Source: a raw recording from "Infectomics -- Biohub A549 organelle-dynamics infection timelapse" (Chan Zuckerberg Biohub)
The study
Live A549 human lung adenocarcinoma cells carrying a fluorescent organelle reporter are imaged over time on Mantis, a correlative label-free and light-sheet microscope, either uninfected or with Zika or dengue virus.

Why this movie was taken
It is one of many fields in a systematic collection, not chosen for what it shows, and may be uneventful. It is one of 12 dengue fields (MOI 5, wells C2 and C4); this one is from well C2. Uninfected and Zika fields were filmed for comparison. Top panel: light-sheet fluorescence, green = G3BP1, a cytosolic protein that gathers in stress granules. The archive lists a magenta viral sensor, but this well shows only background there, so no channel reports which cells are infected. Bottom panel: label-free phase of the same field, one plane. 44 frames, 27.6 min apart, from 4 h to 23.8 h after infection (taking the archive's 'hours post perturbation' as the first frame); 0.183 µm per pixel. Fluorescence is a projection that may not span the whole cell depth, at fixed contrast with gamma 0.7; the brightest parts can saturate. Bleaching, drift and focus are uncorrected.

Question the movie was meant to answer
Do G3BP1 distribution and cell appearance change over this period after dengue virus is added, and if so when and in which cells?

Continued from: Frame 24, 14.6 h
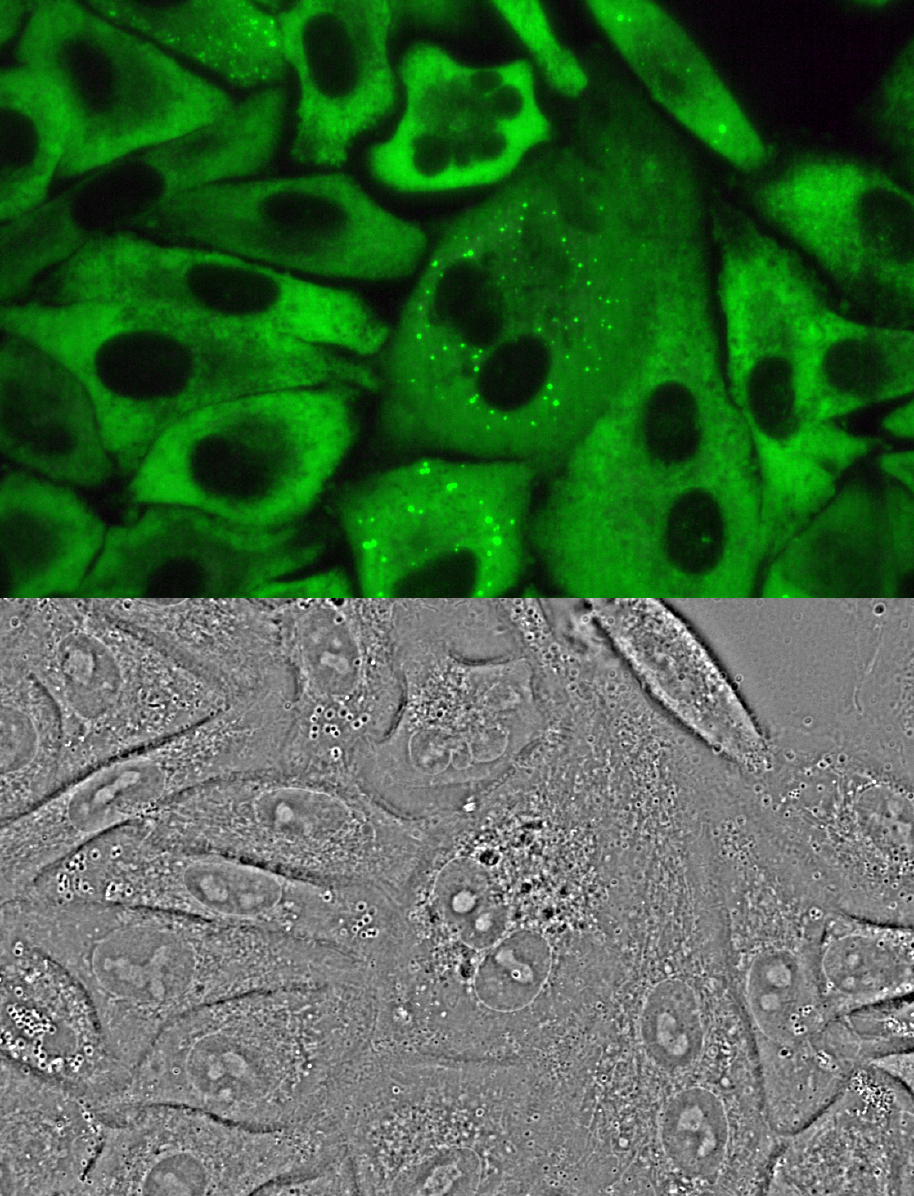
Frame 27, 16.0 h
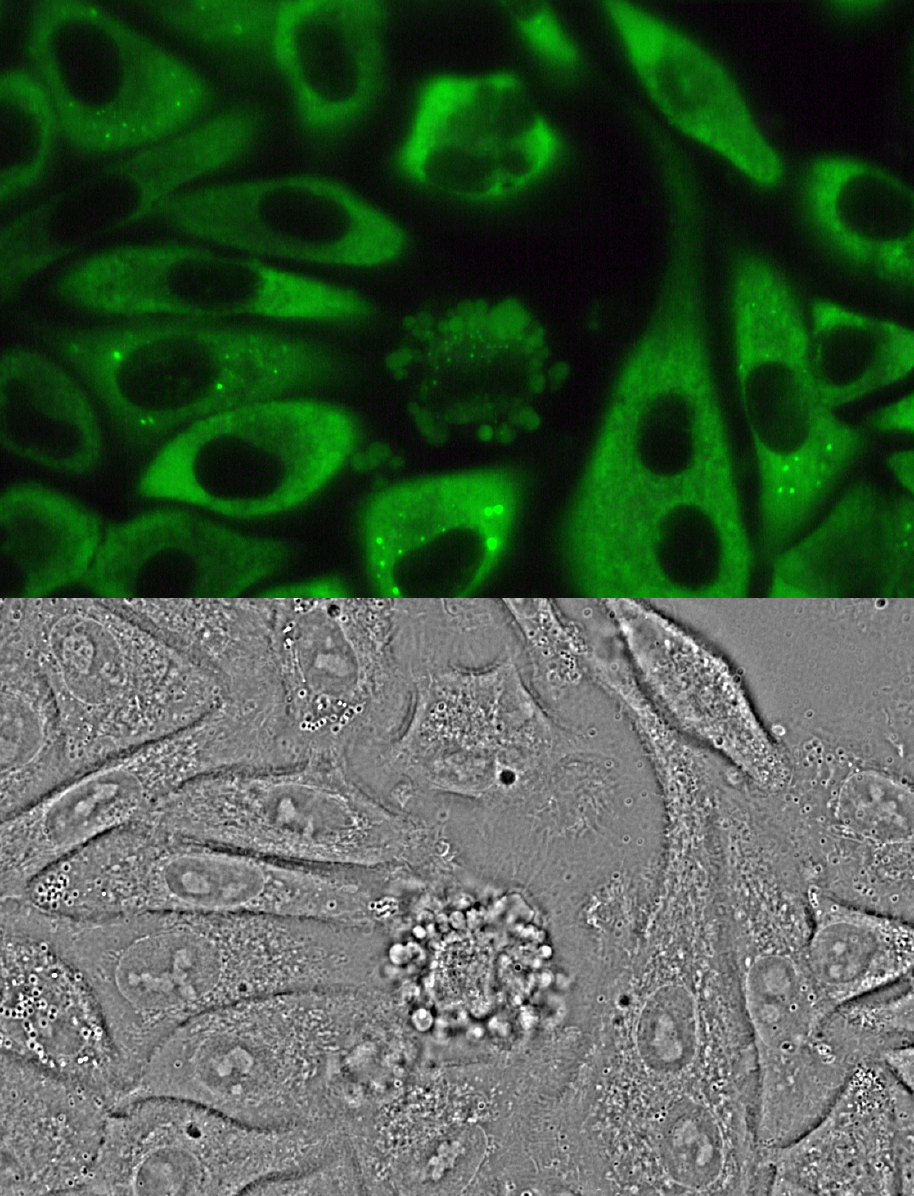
The large central cell dies abruptly: still spread with two intact nuclei at 15.5 h, by 16.0 h it has collapsed into a ball of blebs, leaving bare substrate. Dark vacuoles re-enlarge by 15.1 h and cover about twice their 14.6 h area by 15.5 h, while its granules thin out, so injury was progressing before the collapse. The form suggests apoptosis, in which caspases activate actomyosin contraction and blebbing, although no caspase or nuclear marker confirms it. G3BP1 remains in the blebs with a few foci between them, so the cytosol has not fully leaked out. Prolonged stress or dengue could be the cause, but infection is unmarked.

The stress response also spreads. A cell on the left with a large nucleus forms many granules at 15.1 h and still holds them at 15.5 h; one right of the binucleate cell has clear foci by 15.5 h. The cell below the dead one keeps its granules. Neighbours' apparent shrinkage in G3BP1 at 16.0 h, and the left cell's apparent loss of granules, are probably largely a focus shift, since phase still shows spread cells.

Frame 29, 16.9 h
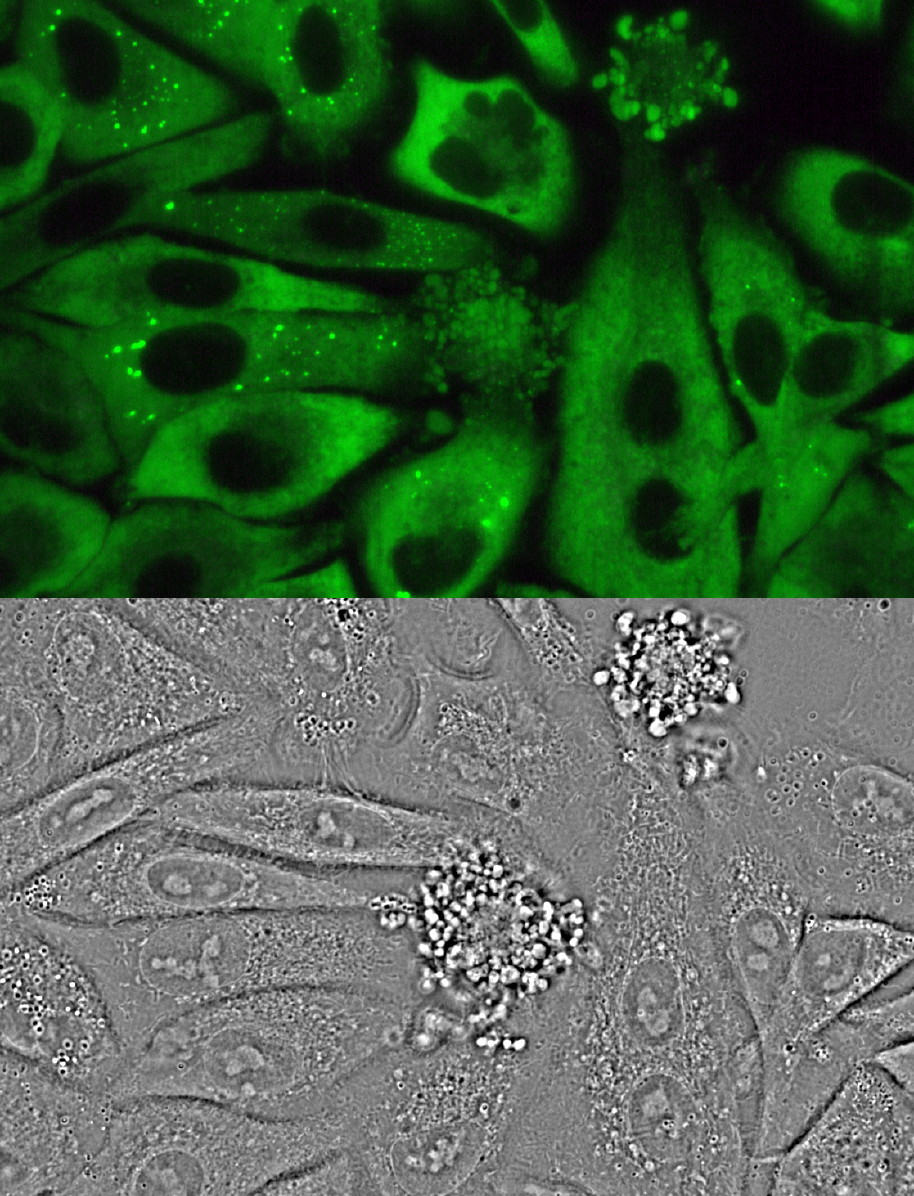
A second cell dies while the stress response spreads. The spindle cell at the upper edge is still elongated at 16.0 h, though thick and refractile in phase, and by 16.4 h it is a blebbing ball. This again suggests apoptosis with actomyosin contraction, unconfirmed by any marker. It showed no clear granules just before death, so a large granule load is not a necessary prelude. The first dead cell breaks into smaller G3BP1-containing blebs that still hold some cytosol.

Two upper-left neighbours have prominent granules by 16.4 h, some of which may have been hidden by focus at 16.0 h. The elongated cell beside the first corpse stays diffuse until 16.4 h, then fills with fine granules by 16.9 h, as expected when translation stalls abruptly and condensates have not yet coalesced. The binucleate cell stays diffuse after its earlier episode, while a neighbour's process apparently slides over its lower nucleus. The clustering could reflect viral spread, shared signals or chance; infection remains unmarked.

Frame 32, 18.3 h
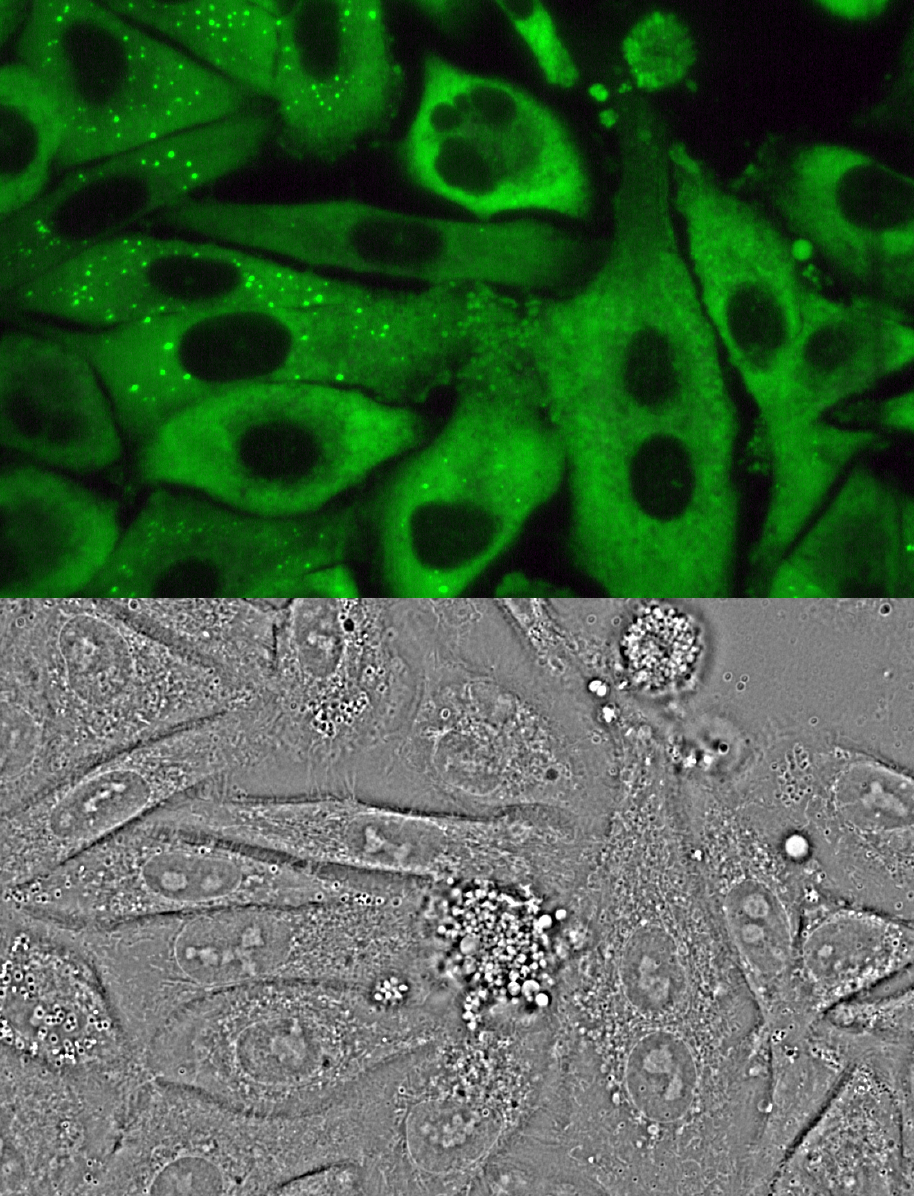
Stress granules keep cycling cell by cell, and some cycles are shorter than before. The elongated cell beside the first corpse pools its fine granules into fewer, brighter ones by 17.4 h, has almost none at 17.8 h and is diffuse by 18.3 h. This fits rapid coalescence, then disassembly as translation probably resumes, in under two hours compared with about three for the binucleate cell. The lens-shaped cell left of the corpse is quicker still: it is diffuse at 17.4 h, full of fine granules at 17.8 h and smooth again at 18.3 h, so they last less than an hour and never coalesce.

Two neighbours to the left of the elongated cell enter as it exits: the one above shows fine granules at 17.4 h, and the one below has many by 17.8 h. A cell at the lower left shows fine foci at 18.3 h, while the cell below the corpse loses most of its granules. Others do not cycle: two upper-left cells keep theirs throughout. Dengue-driven PKR–GADD34 cycling remains plausible but unproven.

No further cell dies. Neighbours spread into the space beneath the first corpse, much as epithelia close over dying cells, and the second corpse compacts while still holding G3BP1. The process over the binucleate cell's lower nucleus withdraws by 17.4 h.

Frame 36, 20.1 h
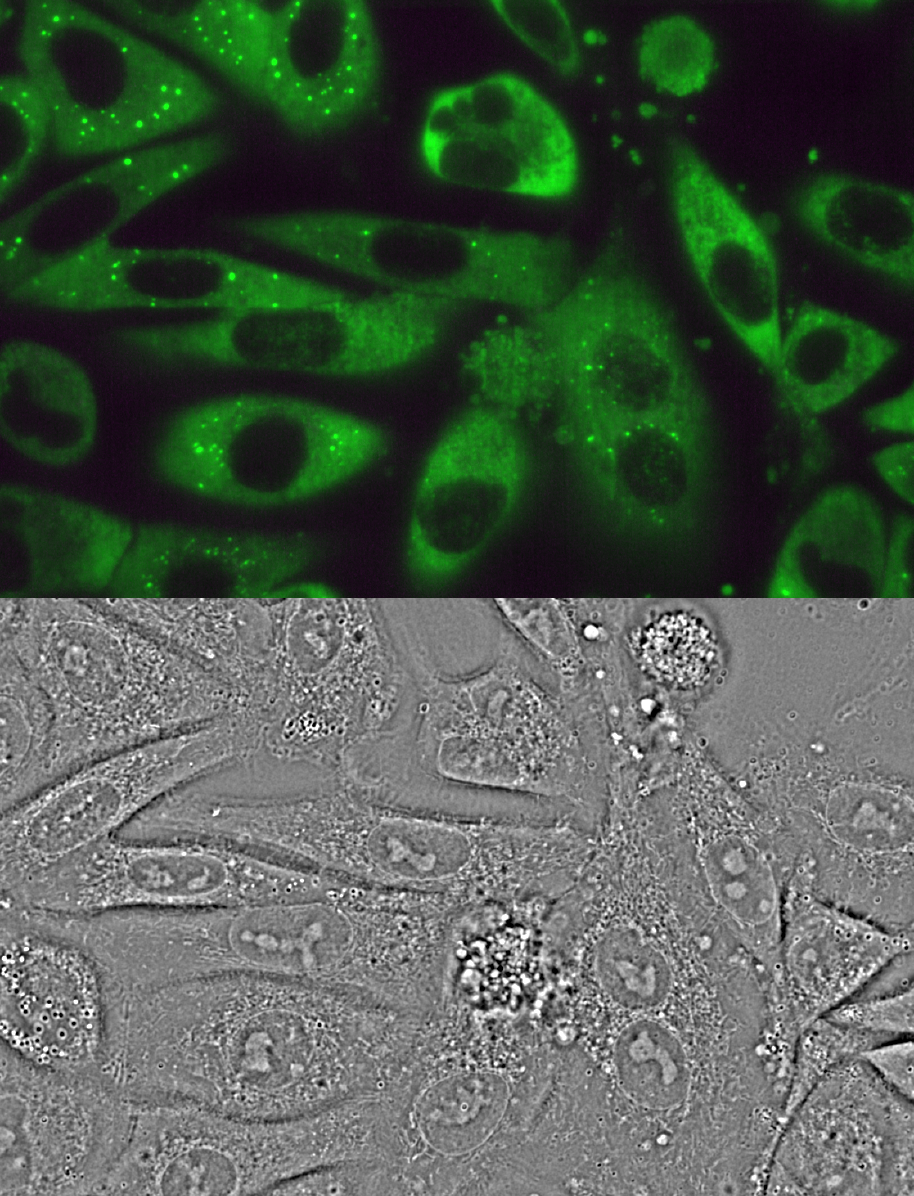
Three cells re-enter the stress-granule cycle after clearing their first set, so the response recurs within individual cells. The binucleate cell, diffuse since about 14 h, fills with discrete granules between 18.3 and 18.7 h and keeps them through 19.7 h. The elongated cell beside the first corpse relapses sooner, with granules back by 19.2 h, only about an hour after it cleared. The lens-shaped cell left of that corpse, smooth at 18.3 and 18.7 h after its brief 17.8 h episode, also has many granules by 19.2 h, coarser than before. This strengthens the case for oscillation: persistent PKR activation could stall translation while GADD34-mediated eIF2α dephosphorylation restores it. Dengue RNA is a plausible driver, but infection remains unmarked.

The large-nucleus cell just above the lens-shaped one, granular since 15.1 h, loses its remaining granules by 19.2 h, while the two upper-left cells keep theirs without a break. Such asynchrony argues against one field-wide trigger. No third cell dies. At 20.1 h, the apparent shrinkage and granule loss in the binucleate cell are probably a focus shift, because phase still shows it spread with both nuclei intact.

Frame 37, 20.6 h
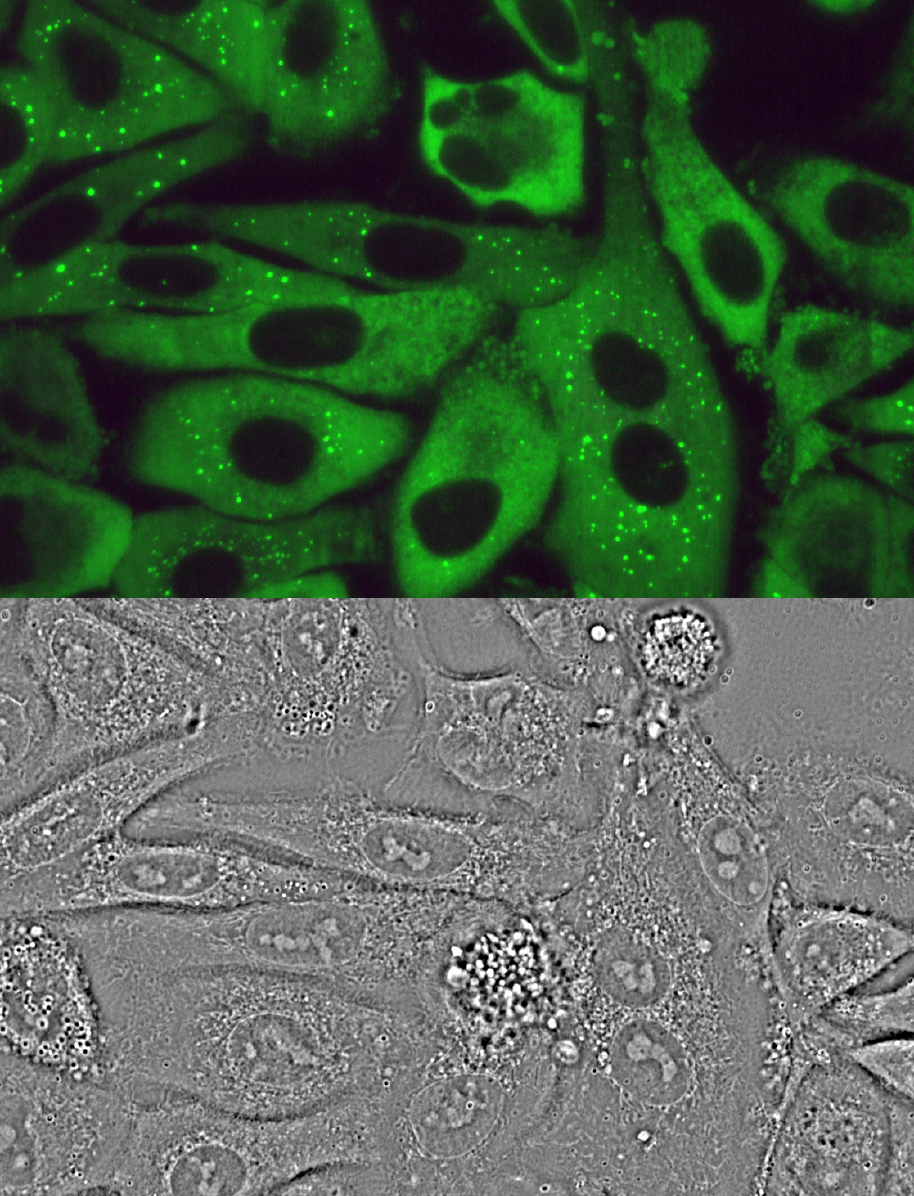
The binucleate cell is still in its second stress-granule episode, now about 1.8 h long, so its translation probably remains stalled. With focus back in the cell body, it shows dozens of granules through its full spread and along its upper arm, confirming that the apparent shrinkage and granule loss at 20.1 h were optical. The clean nuclei also place most of the specks seen over them then in overlying cytoplasm. A thin G3BP1 streak remaining across the lower nucleus is probably a fold or invagination.

The elongated cell and the lens-shaped cell keep their granules; focus could explain the elongated cell's higher count. The large-nucleus cell between them stays diffuse after its 15.1–18.7 h episode, and the brightest cell has formed none. High reporter level alone therefore does not trigger assembly, which favours a cell-specific stress signal, possibly dengue RNA through PKR, though infection remains unmarked.

No new death occurs. Phase shows both corpses uncleared, while G3BP1-filled neighbours nearly close the space beneath the first.

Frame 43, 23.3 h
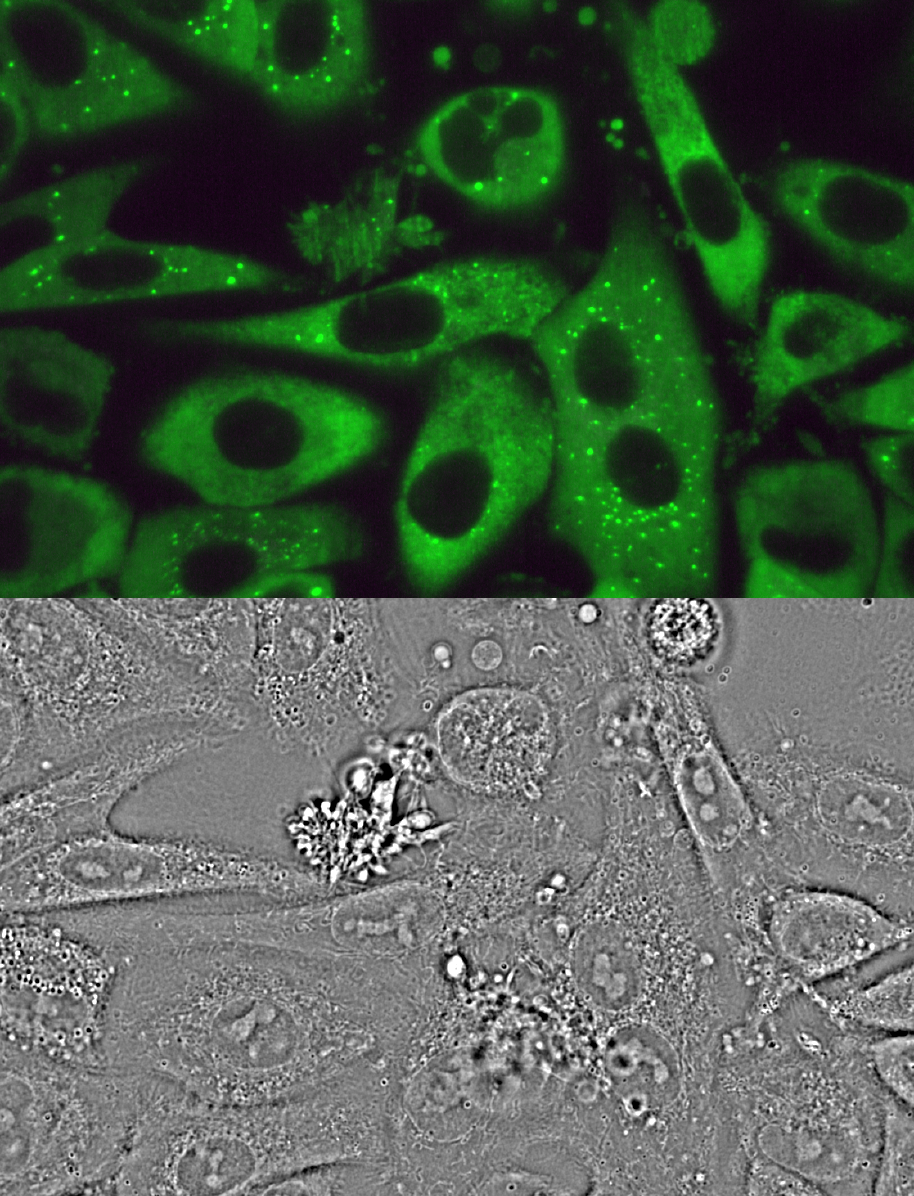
A third cell dies, while the stress-granule cycle reaches the brightest cell for the first time and returns to another. The twice-stressed elongated cell still spreads at 21.5 h, with fewer granules, then contracts and blebs by 22.0 h and breaks into G3BP1-retaining fragments by 22.4 h. This again resembles apoptosis, unconfirmed by a marker. Granules thinned before collapse in the first dead cell too, so their loss need not mean recovery.

The brightest cell assembles coarse granules by 22.0 h and rounds up, keeping only a few foci by 23.3 h. The large-nucleus cell between the elongated and lens-shaped cells, diffuse since 19.2 h, shifts toward the vacated space and shows fine granules again from about 22.4 h, clearer by 23.3 h: a second episode some three hours after its first ended. The lens-shaped cell clears its own by about 22.0 h. The binucleate cell's second episode now exceeds 4.5 h, longer than its first, yet it stays spread, so prolonged granules do not mean imminent death. Dengue-driven PKR signalling could underlie this, but infection is unmarked. Debris from the first corpse disperses over neighbours; engulfment is unproven.

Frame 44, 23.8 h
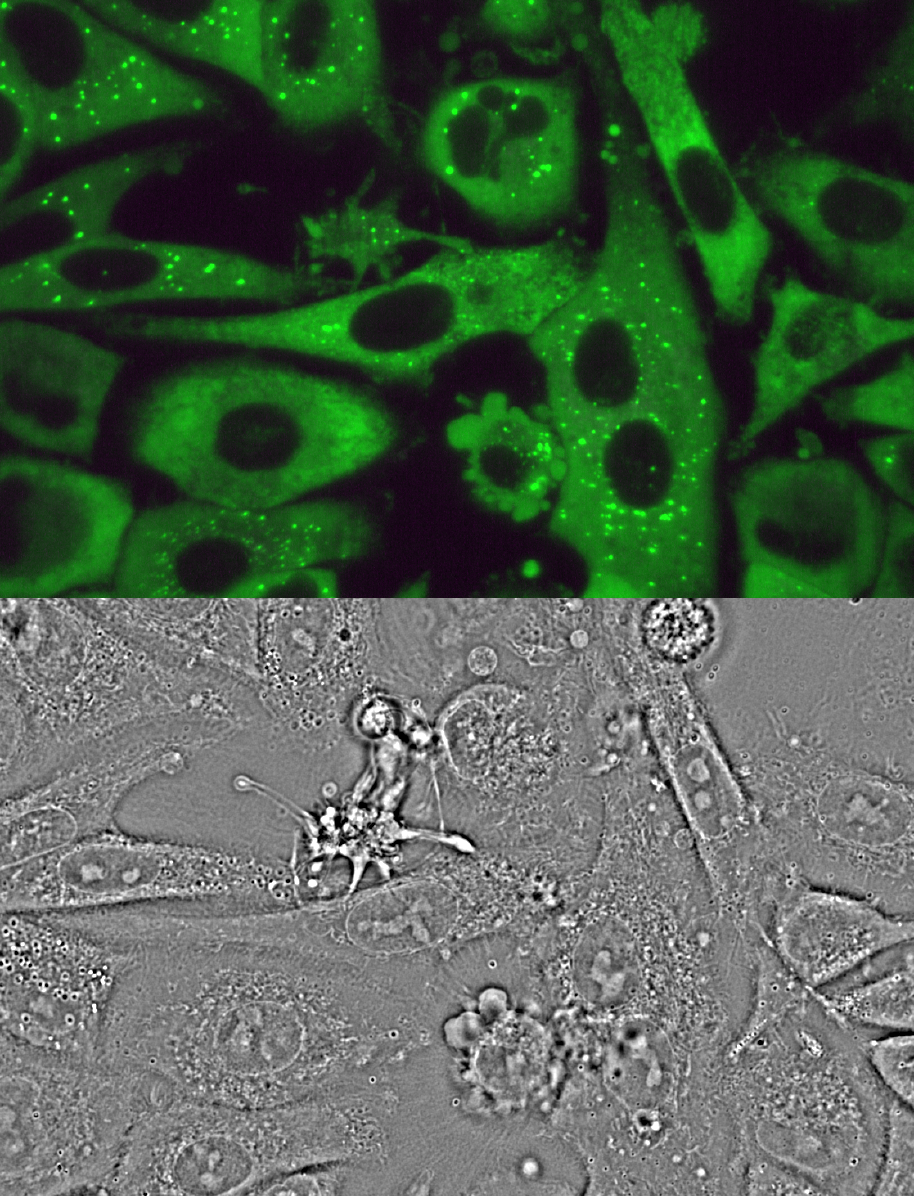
A fourth cell dies in the last interval: the cell against the binucleate cell's left flank, spread at 23.3 h, contracts by 23.8 h into a small body ringed with blebs, exposing substrate. This is the cell below the first corpse that filled with granules at 14.1 h and had lost most of them by 18.3 h, so clearing them did not rescue it. Its nucleus has shrunk but still excludes G3BP1, and the blebs hold G3BP1, so the plasma membrane has probably not ruptured. Apoptosis with actomyosin contraction is likely, unconfirmed by a marker. Bright foci crowd beside its nucleus, where only small ones showed just before; contraction could have packed them together, or stress could have assembled more.

The binucleate cell survives beside it with granules now held for about five hours, while the rounded brightest cell shows more coarse foci, partly perhaps through focus. The lens-shaped cell stays diffuse. G3BP1 condensation thus began near 10.4 h and deaths near 16 h, both cell by cell, and all four dying cells had formed at least a few granules earlier. Dengue remains a plausible cause, but infection is unmarked and this field alone cannot establish it.

